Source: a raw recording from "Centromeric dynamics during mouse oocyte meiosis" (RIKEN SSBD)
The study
A collection of confocal time-lapses of mouse oocytes in meiosis, on SUMO, PIAS ligases, Sgo2 and PP2A at centromeres, and on centromeric cohesion.

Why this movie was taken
It is one of several recordings of oocytes expressing dominant-negative PIAS tethered to kinetochores as a fusion with CENP-C. Here the linker is, by its name, a non-cleavable Rec8 fragment (mNeonGreen-PIAS(dn)-Rec8f(nc)-CENP-C); sister recordings use a version named as cleavable. Left panel: fluorescence, maximum projection of 10 planes 2.6 µm apart; green is mNeonGreen on the fusion, magenta is H2B-mCherry (chromosomes). Right panel: transmitted light, middle plane only. Field 30 µm, 0.119 µm per pixel. 147 frames about 6.02 min apart, 0 to 879 min; the meiotic stage at time 0 is not recorded. Jumps of the whole field are probably microscope re-centring. Images are smoothed, gamma 0.8, with one fixed contrast per channel for this movie, so a weak channel can show mostly background; bleaching is uncorrected. Three frames are missing and black. Depth is lost in the projection. The recording was not selected for its content and may be uneventful.

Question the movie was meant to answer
With this fusion present, how do the chromosomes behave over time, and where and when, if at all, is the green signal detectable?

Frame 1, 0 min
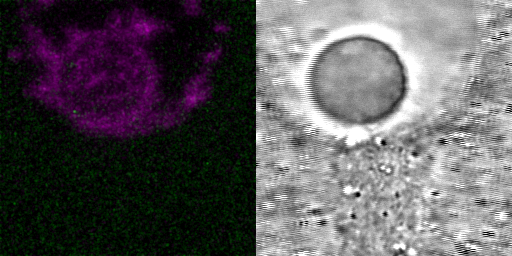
This is a fully grown mouse oocyte still arrested in prophase I, with its nucleus, the germinal vesicle, intact. Transmitted light shows the smooth nucleoplasm set off from granular cytoplasm, and inside it the dense, round nucleolus, about 11 µm across. H2B-mCherry marks chromatin that is still diffuse and thread-like, draped over the nucleolus and along the nuclear edge, with a few brighter clumps; no separate chromosomes can be made out.

When such oocytes resume meiosis, CDK1 activity normally rises, the envelope breaks down, and the chromatin condenses into 20 bivalents. A spindle aligns these, and separase then cleaves Rec8 cohesin along the arms so homologues part, while Sgo2-PP2A protects Rec8 at centromeres and keeps sister chromatids together until meiosis II.

The experiment brings dominant-negative PIAS to kinetochores through CENP-C, probably to disturb SUMO ligation there. The Rec8 linker, named as non-cleavable, should keep the fusion whole when separase becomes active, so the PIAS part would stay at centromeres through anaphase I.

The mNeonGreen fusion is barely detectable: one speck near the nuclear margin rises above the noise. It could be a centromere or a noise spike, and only its persistence in later frames would tell.

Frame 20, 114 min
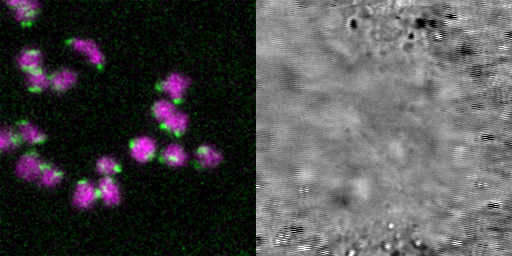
The oocyte has resumed meiosis and entered prometaphase I. Between 18 and 24 min its nuclear envelope breaks down: the smooth nuclear outline and nucleolus vanish, and chromatin then condenses into crowded rods. By 60 min H2B-mCherry shows separate compact bodies, most likely bivalents, which then spread into an open arc around a chromosome-free centre. In other mouse oocytes, microtubules push bivalents outward into such a belt around the forming spindle; that is probably happening here, though the spindle is unlabelled.

The mNeonGreen fusion appears on chromatin faintly at 24 min and as distinct clusters by 30 min, within about 10 min of breakdown. It then brightens to about 42-48 min and resolves into foci at bivalent margins, as expected for CENP-C targeting to kinetochores. One elongated bivalent has a focus at each end, suggesting its homologous centromeres face apart. Before breakdown, signal was lower in the nucleus than in the cytoplasm, so the fusion was probably kept outside until the envelope opened, though new translation could contribute. The speck at 0 min has no clear counterpart at 18 min and was probably noise.

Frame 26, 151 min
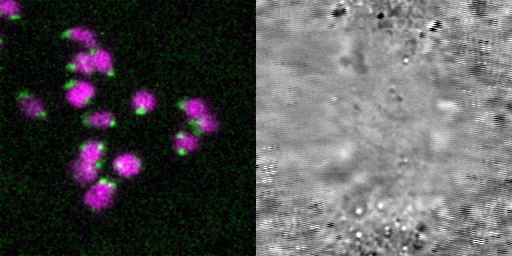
The oocyte is still in prometaphase I, roughly two hours after envelope breakdown, and its bivalents are being repositioned without yet aligning. The open arc flattens into a short row by about 132 min, then breaks up. By 151 min bivalents lie scattered, some across the formerly empty centre. Growing microtubules and shifting, unstable attachments probably drive this, as in other mouse oocytes while the spindle becomes bipolar, but a belt tilting relative to the projection could also fill its apparent hole.

Kinetochore orientation remains mixed. From 144 min a small elongated bivalent carries fusion foci at opposite ends, consistent with its homologous centromeres being pulled apart. Another, at the group's edge, has both foci on one side, and the bivalents' long axes share no common direction.

The mNeonGreen fusion stays on centromeres at similar brightness throughout, and no homologues visibly separate. Since this is well before anaphase is expected, the non-cleavable linker remains untested. Some bivalents leave and re-enter the field, so their number cannot be followed.

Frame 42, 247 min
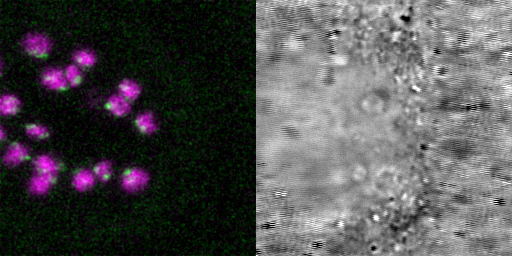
The oocyte remains in prometaphase I, now about 3.8 h after envelope breakdown, and its bivalents show no compact plate in projection. The scattered bivalents of 151 min spread again around a chromosome-free centre, forming a loose ring by about 199-217 min that is still open at 247 min. This could be a prometaphase belt around a bipolar spindle seen nearly end-on: many bivalents now look round, with fusion foci lying over the chromatin instead of at its ends. Unstable attachments that delay congression could also explain it, and without a spindle marker or depth these cannot be separated.

The bivalents sit in smooth, organelle-poor cytoplasm, probably the spindle region, bordered by granular cytoplasm. Both shift together by several micrometres, so this is drift or movement of the whole assembly.

The mNeonGreen fusion stays at centromeres, but its foci are about a third weaker by 217-247 min than at 151-181 min; bleaching, altered orientation or depth, or real loss are all possible. No homologues visibly separate.

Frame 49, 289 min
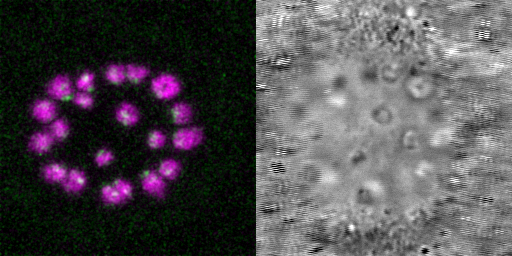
The oocyte remains in prometaphase I or early metaphase I, about 4.5 h after envelope breakdown, and its bivalents have settled into a closed ring. The gap on one side fills between about 277 and 283 min. By 289 min roughly 20 H2B-mCherry bodies can be counted, the full mouse set of unseparated bivalents; most form an oval about 20 by 16 µm, with three inside.

This favours the end-on reading: bivalents probably encircle a spindle pointing along the optical axis, in organelle-poor cytoplasm bordered by granules. One rim bivalent looks ring-shaped from 283 min, as if its arms were seen around a central opening. Alignment along the spindle axis cannot be judged in this view, so delayed congression remains possible.

The fusion's foci persist over many bivalents, faint and variable, consistent with kinetochores facing the poles. No homologue separation is evident, though separation along this axis could be hidden.

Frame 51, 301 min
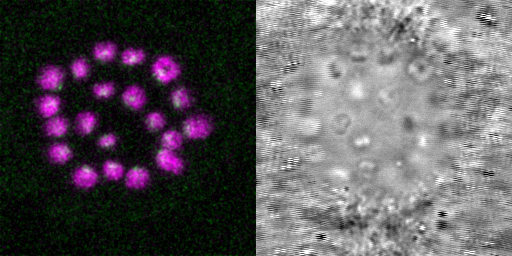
The oocyte is still in prometaphase I or metaphase I, about 4.7 h after envelope breakdown, and its bivalents are spreading from a crowded ring into a more evenly spaced disc. Two rim bivalents shift inward by 295 min, raising the number inside from three to five, while overlapping neighbours on the opposite rim come apart by 301 min. All 20 H2B-mCherry bodies are now resolved, so the unchanged count and wider gaps reflect rearrangement of whole bivalents, with no sign of homologues parting.

Several of the smallest bivalents lie inside, an arrangement known from other metaphase plates, which supports an end-on view. In transmitted light, however, bivalents range from dark to bright, probably because they sit at different depths, so the plate may be tilted or incompletely aligned.

The fusion persists as weak signal over chromatin, with few distinct foci. One marginal focus stays with its bivalent but fades by 301 min; bleaching, orientation or reduced binding could explain this.

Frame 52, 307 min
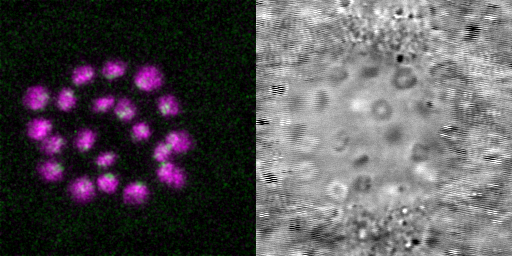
The oocyte remains in prometaphase I or metaphase I, and its bivalents move mostly as one assembly. All 20 H2B-mCherry bodies shift together by about 2 µm, and the array also turns by roughly 6-7° counter-clockwise. Drift or rolling of the oocyte could do this, as could movement of the spindle.

Smaller local movements add to it: two rim bivalents now overlap, and two of the five inner ones have closed up. In transmitted light, the smallest inner bivalent changes from bright to dark while its inner neighbours keep their contrast. It probably moved in depth, perhaps along the spindle axis as attachments pull it, though refocusing could contribute. The count is unchanged, so there is no sign of homologues parting.

The fusion's foci are visible on several rim bivalents and paired on one, only slightly brighter than at 301 min. Beneath such flicker they have dimmed slowly, by about 40% over the past two hours. Orientation, depth and noise can explain the flicker, but a long, gradual decline fits bleaching or slow loss from kinetochores. The rim bivalent's central opening has faded in H2B-mCherry, probably because it tilted.

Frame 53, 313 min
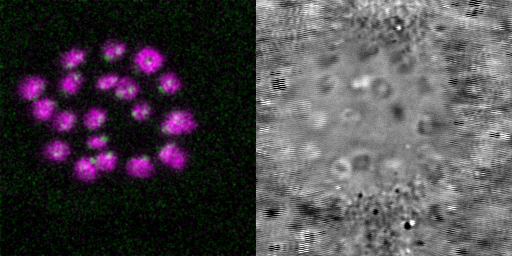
The oocyte is still in prometaphase I or metaphase I, with single bivalents jiggling inside a steady assembly. The bivalents and bordering granules shift together by about 2.3 µm, so this is mostly drift or movement of the oocyte. Relative to that shift, several bivalents move about 1 µm: two inward from the rim, and a small inner one sideways. The last also loses the dark contrast it had in transmitted light, so it probably moved in depth again. Such back-and-forth motion fits kinetochore attachments pulling and adjusting, though refocusing could contribute.

The mNeonGreen fusion remains at centromeres. That small bivalent now has a clear focus at one end, and an inner neighbour shows foci on opposite sides where one central patch was seen, probably because it tilted. The large rim bivalent's central opening is visible again, which also suggests reversible tilting. The two overlapping rim bivalents have nearly merged in projection; allowing for that, the count remains 20, with no homologue separation evident.

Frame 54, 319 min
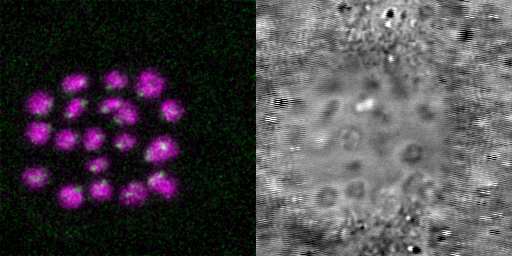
The oocyte is still in prometaphase I or metaphase I, with bivalents tilting and moving within a largely intact array. The array and bordering cytoplasm shift together by about 3 µm, mostly from drift or movement of the oocyte, and the array turns back roughly 5° clockwise. Beyond this, one rim bivalent moves outward and a few others move inward by 1-2 µm, and two touching rim bivalents come apart.

An inner bivalent that looked ring-like in transmitted light now looks rod-like, with fusion signal at both ends, so it probably tilted and exposed its opposing centromeres. The large rim bivalent has again lost its central opening. Two small inner bivalents change in opposite ways, one regaining dark contrast and the other losing it; refocusing alone would hardly do this, so separate movements in depth, probably driven by kinetochore attachments, are likelier.

The fusion remains at centromeres. Only 19 H2B-mCherry bodies resolve in both frames, so 20 assumes one overlapping pair. No homologues visibly part.

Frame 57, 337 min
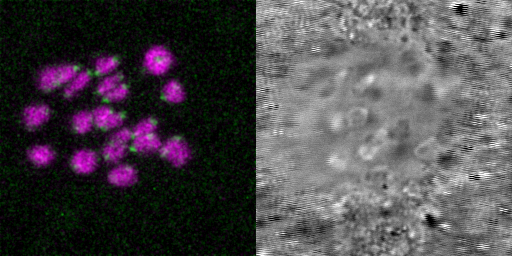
The oocyte is still in prometaphase I or metaphase I, about 5.2 h after envelope breakdown, and its evenly spaced bivalents are regrouping. At 325 min the array is still open. By 331 min the large rim bivalent and its neighbours crowd together, and by 337 min this rim bivalent has moved inward by about 3 µm beyond the overall shift, leaving a gap in the rim, while inner bivalents overlap in small clusters.

Several inner bivalents now look elongated along roughly the same oblique direction, with sharper mNeonGreen foci at their ends. They have probably tilted so that their opposed centromeres lie more in the image plane, showing the fusion clearly rather than binding more of it. Tilting of the whole spindle could contribute, but the array keeps its overall dimensions and some rim bivalents stay round, so local, attachment-driven movement is also likely.

Allowing for overlaps, the bodies still fit about 20 intact bivalents. The clusters do not form two separating sets, so anaphase has not visibly begun.

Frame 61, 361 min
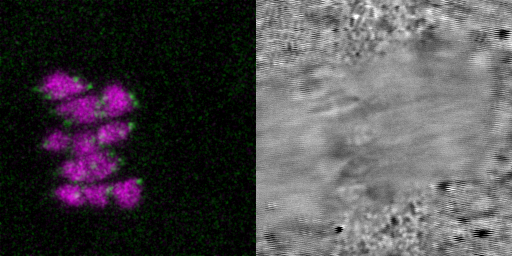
The oocyte's spindle has probably swung from near end-on to lying largely in the image plane, turning its ring of bivalents toward edge-on. Between 337 and 361 min the array narrows from about 20 to 12 µm across while keeping its roughly 16 µm length, as a tilting disc would. Transmitted light now shows fine streaks through the organelle-poor zone, probably aligned spindle microtubules, running roughly parallel to the bivalents' long axes. This strongly supports the end-on reading; the tilting at 337 min was probably the start of this whole-spindle turn more than local movement.

Many bivalents now look elongated across the plate, and mNeonGreen fusion foci mark several ends facing outward, consistent with homologous centromeres pulled toward opposite poles. The plate remains loose, with up to three bodies side by side in a row, from residual tilt, incomplete congression, or both. Overlap prevents a count, but the bodies do not form two separating sets, so this is still late prometaphase or metaphase I.

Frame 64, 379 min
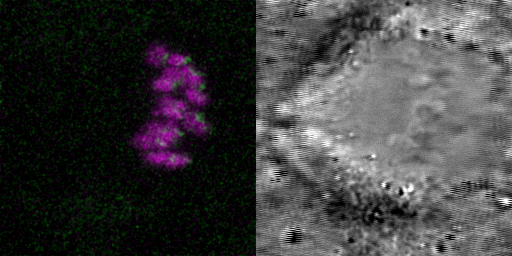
The oocyte has entered anaphase I, about 5.8 h after envelope breakdown. At 367 min its bivalents still form one loose plate with mNeonGreen fusion foci at both faces; by 373 min two H2B-mCherry sets lie roughly 12 µm apart, with no evident bridge. Separase has presumably cleaved arm Rec8, letting the spindle pull homologues apart. One small chromosome runs ahead of its set, focus leading. The imperfect plate did not prevent this transition, in line with the weak checkpoint response to a few misaligned bivalents in mouse oocytes [PMC3898714].

Fusion foci persist, mostly on the pole-facing side of the set that stays in view. Separase cutting the linker should free mNeonGreen-PIAS(dn) from CENP-C, so retained foci are compatible with an uncleaved linker. They do not prove it: in two sister recordings with the linker named as cleavable, foci also remain visible through anaphase I.

By 379 min the other set has left the imaged volume, through further separation, movement or re-centring. Granular cytoplasm now narrows the organelle-poor zone on the midzone side, possibly an early cleavage furrow, though a focus change could contribute. Sister cohesion cannot yet be judged.

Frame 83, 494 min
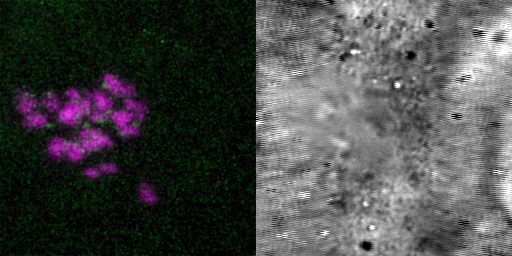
The oocyte finishes anaphase I and moves directly toward meiosis II. By 397 min the followed chromosome set lies in a small, rounded and cleft cell body with very little diffuse fusion signal, probably the forming polar body. From 409 min H2B-mCherry instead shows a compact wedge about 8-10 µm across beside a cell boundary. Its fusion foci face away from that boundary, opposite to the set at 379 min, so this is probably the other, oocyte-retained set.

The mass stays compact until about 439 min, loosens by 445-458 min and scatters into separate bodies by 476 min. A new spindle is probably forming in the organelle-poor zone. By 494 min the bodies regroup loosely, without a plate, and one lies about 6 µm apart, consistent with prometaphase II.

The brightest fusion foci are about twice as bright at 433-439 min as just before anaphase I, then halve by about 470 min as the chromosomes scatter. Compaction and later dispersal can explain much of this; the fall is fast compared with the earlier slow dimming, so bleaching alone is unlikely, but dissociation is possible. The fusion therefore outlasts separase activation. Cleavable-linker recordings also retain foci at this stage, with a smaller rise, so this is compatible with an intact linker without showing it. Two small bodies lie end to end at 494 min, but overlap prevents a count or telling sister pairs from prematurely separated chromatids.

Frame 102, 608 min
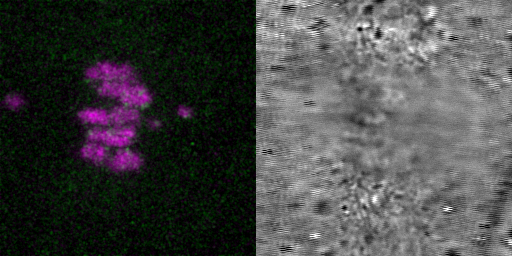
The oocyte rebuilds its spindle for meiosis II and gathers most chromosomes into a loose plate, but a few small bodies fail to stay on it. The body lying apart at 494-512 min rejoins the group by 518 min. By 530-560 min H2B-mCherry bodies form an open disc of about 20, near the number expected for intact sister pairs, though overlap makes this approximate. From 572 min they elongate along a common axis, and the array narrows from about 13 to 8-9 µm by 608 min. Parallel streaks in the organelle-poor zone, probably microtubules, suggest that the spindle again turned from end-on to side-on; congression may add to the narrowing.

Small bodies lie off the plate from 566 min, and at 608 min they flank it on both sides, up to about 12 µm from its centre. Poleward excursions this large are normal in early prometaphase II, but congression there is usually complete about 2.5 h after anaphase I onset [PMC6680117]; here it is almost 4 h. Several carry only about 20-40% of the H2B signal of an average chromosome at this stage, whereas the smallest intact bivalents carried roughly half the meiosis I average. This makes prematurely separated single chromatids plausible, although depth and focus may dim them and small unaligned sister pairs remain possible. Two at 572 min lie near or beyond the cell boundary and may belong to the polar body.

The mNeonGreen fusion keeps weak foci through 608 min, dipping briefly near 578 min, without a steady decline. There is no clear anaphase II.

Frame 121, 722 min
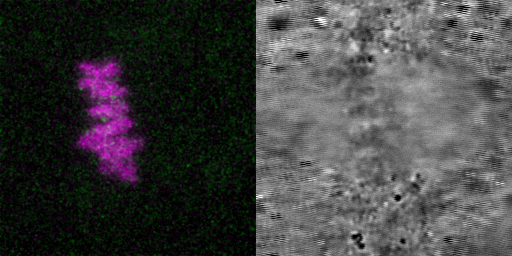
The oocyte brings its stray chromosomes onto the meiosis II plate and reaches metaphase II or close to it. A body lying up to about 13 µm from the plate's centre stays off it through 626 min and merges by 638 min. The plate then opens and tilts at 644 min, and two other bodies lie clear of it. One rejoins by about 680-686 min; the other moves in from a gap of about 9.5 µm at 686 min to 4.5 µm at 692 and 2 µm at 698 min, and has merged by 704 min. This is late congression, about 5.5 h after anaphase I onset, against about 2.5 h in other mouse oocytes [PMC6680117].

The bodies seen at 644-698 min carry roughly 0.6-0.8 of an average chromosome's H2B signal, within the range of small sister pairs. Capture by the spindle probably drew them in, but joining the plate does not prove biorientation. By 722 min the plate is about 15 µm long and locally 5-6 µm across, lying across a streaked, organelle-poor spindle zone. Its transient opening was probably spindle tilting, but attachment changes could contribute.

A compact plate implies mostly bioriented sister pairs, so centromeric cohesion has probably largely held; a few single chromatids cannot be excluded. No anaphase II is seen, consistent with the metaphase II arrest usual in unfertilized oocytes.

The fusion still marks several chromosomes at 644-668 min, including off-plate ones, but few foci stand out at 704-722 min; crowding in the edge-on plate, bleaching or loss could explain this.

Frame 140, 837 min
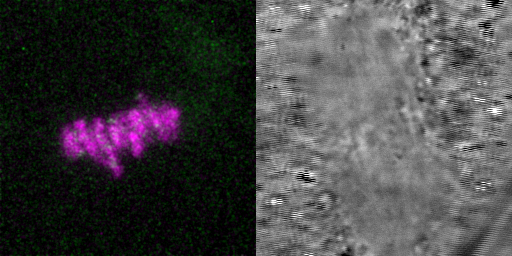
The oocyte remains in metaphase II, about 7.8 h after anaphase I onset, while its spindle turns through almost 90° without separating sisters. The H2B-mCherry plate swings counter-clockwise in the image plane, gradually and slightly faster before 759 min. The streaked, organelle-poor spindle zone and bordering granules turn with it, so the spindle moves together with surrounding cytoplasm. The whole oocyte may be rolling; a nearby boundary keeps its place, but the edge of a round cell would.

The plate stays about 14-15 µm long, yet single chromosomes project from it: one at its end by 771 min, a small body just off one face at 783-789 min, then arms reaching poleward on either face through 837 min, some about 5-6 µm from the plate's midline. They probably shift on unstable attachments, though a prematurely separated chromatid could look the same, and a long arm can project while its centromere stays aligned. In other mouse eggs attachments are largely stable by metaphase II [PMC6680117].

The mNeonGreen fusion shows only weak flecks over chromatin, a little above noise. A diffuse haze in granular cytoplasm from 783 min could be unbound fusion or autofluorescence.

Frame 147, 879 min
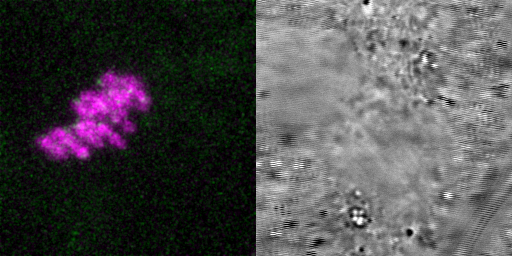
The oocyte is still in metaphase II when the recording ends, about 8.5 h after anaphase I, with a plate that keeps loosening but does not split into two sets. The plate turns roughly another 20° counter-clockwise, mostly after 849 min, continuing the earlier spindle or oocyte rotation. It stays about 14 µm long but becomes stepped from about 855 min, as two chromosome blocks slide out of register. The step runs roughly along the probable spindle axis, and the blocks stay joined, so tilt or uneven alignment explains it better than anaphase II. A similarly two-block plate ends a sister recording with the cleavable linker, so the step is not specific to this fusion.

One rod-like chromosome reaches poleward until 867 min, then shortens or merges with the plate by 873-879 min. It was probably a sister pair shifting on unstable attachments or reorienting, but a single chromatid remains possible.

The mNeonGreen fusion shows scattered weak flecks over the plate, several times more than an equal area of cytoplasm. Some fusion therefore probably remains on chromosomes, though bleed-through from the brightening H2B-mCherry may contribute and centromeres cannot be picked out. The lack of visible sister separation suggests that centromeric cohesion held for most chromosomes.

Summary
The oocyte begins in prophase I, its nucleus intact and chromatin diffuse. Between 18 and 24 min its envelope breaks down and chromatin condenses into bivalents, which probably spread around a forming spindle. At 289 min about 20 form a ring, then a more evenly filled disc by 319 min, best read as a plate seen nearly end-on. From 337 to 361 min the array narrows as the spindle probably swings side-on. Homologues separate between 367 and 373 min, presumably after separase cleaves arm Rec8, and a small cleft cell body at 397 min suggests polar body formation.

The set that probably stays in the oocyte is compact until about 439 min, then disperses. It re-forms a plate without an interphase nucleus, consistent with sister pairs mostly held by protected centromeric cohesion. Stray bodies lie off this plate from 566 min, and the last visible one joins by 704 min. The plate is tightest near 722 min, then turns and loosens; at 879 min it is stepped but unsplit. This fits metaphase II arrest, with unstable attachments probably shifting chromosomes.

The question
The movie answers partly. With the fusion present, homologues part at 367-373 min and chromosomes form a metaphase II plate without visible wholesale sister separation (722-879 min), after unusually late congression. Fusion signal is not convincing at 0-18 min, appears on chromatin at 24-30 min and resolves into centromeric foci that are brightest at about 42-80 min and dim slowly through meiosis I. Foci persist through anaphase I, are about twice as bright at 433-439 min, when chromosomes are compact, and halve by about 470 min. From about 500 min they are weak but do not decline steadily; few stand out in the crowded plate near 704-722 min, and flecks a little above noise remain at the end, possibly with some H2B bleed-through. Outlasting separase activation fits an intact linker, but two recordings with the cleavable linker also keep foci after anaphase I and in meiosis II. This movie therefore does not show that the linker resisted cleavage. Overlap hides single chromatids, and without recordings lacking PIAS(dn), its effects cannot be assigned.

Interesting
1. Anaphase I starts from a loose plate, about 5.8 h after envelope breakdown. A published account puts mouse meiosis I congression and metaphase at about 4 h each [PMC6680117], but four sister recordings with either linker start anaphase at about 5.1-6.7 h, so this timing is ordinary here. Weak checkpoint response to a few misaligned bivalents is known in mouse oocytes [PMC3898714]; tilt may also exaggerate the looseness. An effect of the fusion is doubtful; uninjected controls with Mad2 and securin reporters would test it.

2. Small bodies lie off the meiosis II plate from 566 to 698 min, up to about 5.5 h after anaphase I onset, when congression usually ends by about 2.5 h [PMC6680117]; others project later (771-867 min). Several at 566-614 min carry only 20-40% of an average chromosome's H2B signal, which favours single chromatids, whereas those at 644-698 min are bright enough for sister pairs. The excursions and late congression are fairly certain, their identity is not, because depth affects brightness; chromosome spreads with centromere counts, or 3D kinetochore tracking, would decide.

3. The fusion reaches centromeres only within about 10 min of envelope breakdown, with lower nuclear than cytoplasmic signal beforehand. Nuclear exclusion could confine its centromeric action to after breakdown, though continuing translation could also contribute. The same sequence in four sister recordings makes the timing robust; confidence in exclusion is moderate. Holding oocytes in prophase longer, blocking translation before release, or adding a nuclear localization signal would separate these.

